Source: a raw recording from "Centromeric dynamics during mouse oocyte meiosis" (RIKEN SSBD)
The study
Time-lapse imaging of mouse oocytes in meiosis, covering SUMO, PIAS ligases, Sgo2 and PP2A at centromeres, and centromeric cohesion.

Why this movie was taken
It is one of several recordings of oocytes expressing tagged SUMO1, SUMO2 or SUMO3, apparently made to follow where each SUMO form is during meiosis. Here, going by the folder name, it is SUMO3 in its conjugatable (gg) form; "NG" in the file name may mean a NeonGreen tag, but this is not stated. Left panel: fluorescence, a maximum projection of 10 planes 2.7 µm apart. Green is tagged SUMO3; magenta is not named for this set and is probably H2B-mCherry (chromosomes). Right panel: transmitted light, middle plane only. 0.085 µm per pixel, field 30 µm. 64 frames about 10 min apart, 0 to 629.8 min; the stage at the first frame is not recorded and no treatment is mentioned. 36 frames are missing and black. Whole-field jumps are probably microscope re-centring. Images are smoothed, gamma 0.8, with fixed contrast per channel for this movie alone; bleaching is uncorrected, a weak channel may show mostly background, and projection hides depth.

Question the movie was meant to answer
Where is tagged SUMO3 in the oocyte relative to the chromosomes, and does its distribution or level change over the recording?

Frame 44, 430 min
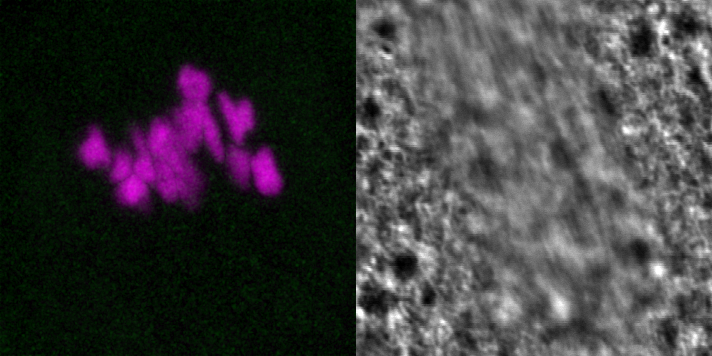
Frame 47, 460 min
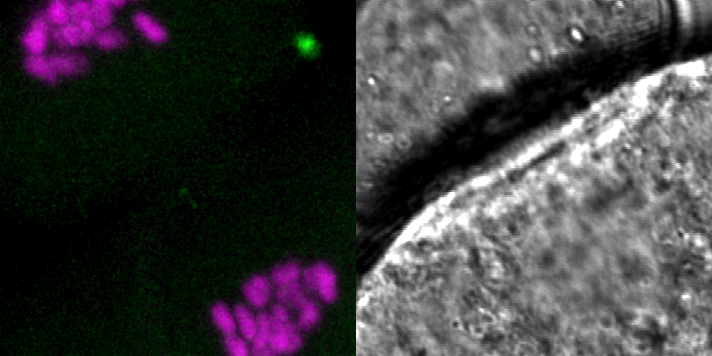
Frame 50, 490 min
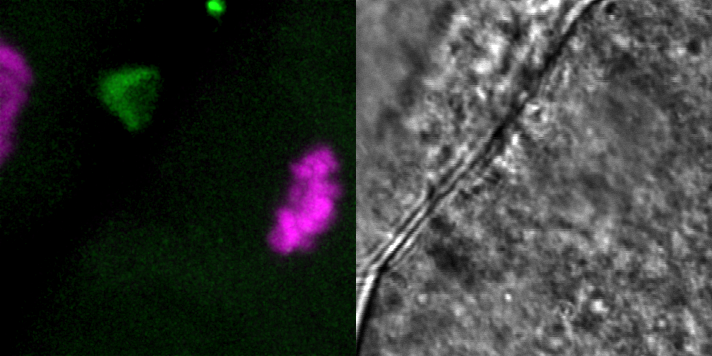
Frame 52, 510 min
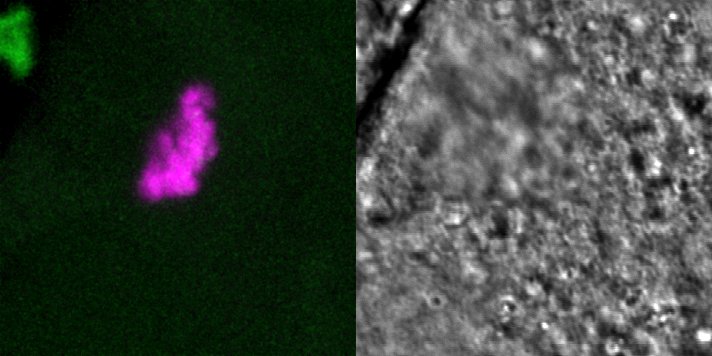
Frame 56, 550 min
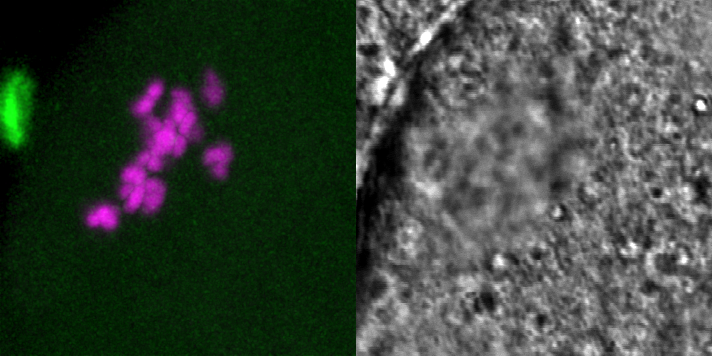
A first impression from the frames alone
A large chromatin-free SUMO3 body forms at the division site and keeps brightening after the cells have separated. Seen: two faint SUMO3 foci lie between the chromosome sets at 460 min. At 490 min a triangular SUMO3 body about 5 by 3.5 µm lies at the boundary, brighter along its edges. It is brighter at 510 min, and by 550 min about 7 µm long with one especially bright edge. It is the brightest SUMO3 structure after nuclear breakdown, far stronger than any chromosomal signal. Known: the mouse oocyte midbody is large and translationally active [PMC10654508]. Inference: SUMO3 binds or is conjugated to midbody material, or the midbody's own ribosomes translate the introduced SUMO3 mRNA locally. Local translation would explain growth in a body that may already be cut off from the oocyte. An overexpression aggregate is the main alternative.

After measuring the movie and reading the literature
Tagged SUMO builds up on the egg's division remnant
When a mouse egg cell pinches off its first polar body, fluorescently tagged SUMO (a small protein that cells attach to other proteins) collects in a bright, chromosome-free body about 5-7 µm long at the division site, very probably the midbody left by the division, in 5 of 5 dividing cells examined; why it collects there was not tested.

What cannot be said comes first: these data hold no midbody marker, no conjugation-dead SUMO and no free tag, so identity is inferred and the cause is untested. One paper saw endogenous SUMO-2/3 only on chromosomes at anaphase I (PMC11496499).

As the mouse oocyte finishes meiosis I it pinches off a polar body, leaving a midbody between the two cells. In this movie tagged SUMO3 is weak and diffuse until that moment. Then a chromatin-free body appears at the division site, the brightest SUMO3 object since nuclear breakdown. At 490 min it is 5.4 by 4.8 µm; by 550 min about 7 µm long, partly out of frame. A detector finds it in 5 of 5 available frames from 490 to 550 min and nothing of 3 µm² or more from 20 to 430 min. Two corrections: one 'focus' at 460 min is a separate spot in the gap, and the later brightening is mostly that of the whole cell (body over cytoplasm 5.0 to about 6).

The body appears in 5 of 5 dividing oocytes (3 SUMO3, 1 SUMO2, 1 SUMO1) and not in the 1 that does not divide. Its birth from a midzone band or disc is seen in 2 of 5, L22 and L25. It stays visible for about 60-100 min in all five. The sequence matches the MKLP1-marked mouse meiotic midbody and remnant (PMC10654508); I put that identity at about 90%.

Why SUMO gathers there is open. Conjugation to, or binding of, midbody proteins is simplest: SUMO is already stated to accumulate at somatic midbodies (PMC7390632). Local translation, the first reader's extra, is neither shown nor excluded. In 3 of 5 cells the body outgrows its cytoplasm during assembly, which fits translation but equally recruitment; in 2 of 5 it does not, and later all roughly level off, though clipping hides some late signal. Abscission may come only after the MII spindle forms, so the body need not be cut off. Non-specific trapping of the fusion remains a real rival, especially since SUMO1 is only about 2-fold enriched. An aggregate is unlikely given the same place, time and size in five cells. The maximum projection leaves the body's depth uncertain but could not create it five times.

The source paper was not found in the open collection, and its Fig. 1E may show this body. SUMO at a midbody is known; what I did not find in print is tagged SUMO persisting on the mouse meiotic midbody. The deciding test is endogenous SUMO with MKLP1 in uninjected telophase oocytes, beside conjugation-dead SUMO and free NeonGreen.

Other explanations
1. Non-specific trapping of the NG fusion in a dense midbody, or its bulk as displaced cytoplasm: about 20%. For: all three SUMOs do it, and SUMO1 L5 is only about 2-fold over cytoplasm. Against: up to 12-fold in L25, with structured rims and bands. No free-NG movie exists to test it.

2. Local translation of the injected mRNA (first reader): about 15%. For: poly-A RNA, ribosomes and new protein are enriched there, and 3 of 5 bodies outgrow their cytoplasm during assembly. Against: L19 and L5 do not; after assembly all five roughly track cytoplasm (clipping permitting). Recruitment alone also gives early growth, so growth does not separate the two. The cited paper finds abscission apparently only after the MII spindle forms, so the body need not be cut off. Magenta reporter is scarcely enriched, but chromatin could capture it. Untested.

3. Overexpression aggregate: about 7%. For: separate small bright spots exist (main f47, L5 f46). Against: same place, stage and size in 5 of 5.

4. Debris or fragment in the perivitelline gap: about 3%. For: the main f50 body lies in a dark gap over granular material, and its origin is not seen in that movie. Against: L22 f54 and L25 f49 form from a midzone band.

5. Focus, bleed-through, projection or splice artefact: under 2%. No magenta object of matching strength; continuous across frames in five cells.

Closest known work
Nearest, both opened:
- PMC10654508: mouse meiotic midbody, cap and remnant with MKLP1/PRC1, RNA and translation. Same: place, timing, dome shape, persistence to MII. Differs: none of the passages I read mention SUMO.
- PMC7390632: states that SUMO accumulates at the midbody during cytokinesis (citing Fu 2005, Nie & Boddy 2016, Pelisch 2017, not opened) and that KIF4A SUMOylation promotes abscission. Differs: somatic human cells.
Left as new: tagged SUMO1, 2 and 3 on the mouse meiosis I midbody and its persistence there for an hour or more.

Others opened:
- PMC6679583: GFP-SUMO in the C. elegans oocyte central spindle in early anaphase I, gone by late anaphase. Here it builds later and persists.
- PMC11496499: endogenous SUMO-2/3 in mouse oocytes, chromosomal only at anaphase I. In apparent conflict; no telophase stage in its list.
- PMC4616058: SENP3 in mouse oocytes, SUMO immunoblots; no midbody SUMO in passages read.
- PMC13689505: midbody remnant review; no SUMO in passages read.

Not opened: PMC3322456 and PMC2366111 (not in the open collection; the first id was guessed from a reference list). Either may bear on this.

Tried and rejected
- Growth after separation as evidence for local translation: after dividing by cytoplasm, L19 (5.0 to about 6) and L5 (about 2 throughout) barely grow; L25 (3.1 to 12), L22 (2.3 to about 6) and L16 (2.3 to about 4) do, mostly early. My first version said only L25 clearly outgrew cytoplasm and that L16 levelled at 3-3.5; both were wrong and are corrected.
- The bright f47 spot as a precursor: in the gap and apparently still separate at f50.
- Chromatin fragment: magenta only about 2-4% of green in L19; but about 17% in L25, where scaling differs, so true co-enrichment there is not excluded.
- SUMO3-only effect: SUMO2 L16 and SUMO1 L5 also show it.
- Fate: L5 body overlies the oocyte by f57, is a fragment at f59, not seen at f60-62; L16 not in view at f58. Uptake, loss and exit cannot be separated.
- Absolute comparison between SUMO forms: each movie has its own contrast, so not made.
- The detector also finds objects of 3 µm² or more before anaphase in L23, L16 and L5 (nuclear and early prometaphase bodies, some later spots in L5 to f24 and L16 to f24); so it is not specific to midbodies, and position and timing are needed.
- Projection and processing: a maximum projection of 10 planes 2.7 µm apart can stack objects, so whether the body lies in the gap, the egg or the polar body is not settled, and it favours bright noise. It cannot invent a 5 µm body recurring at the division site in five cells. Black-point clipping could inflate ratios; clipping at white lowers late ones.

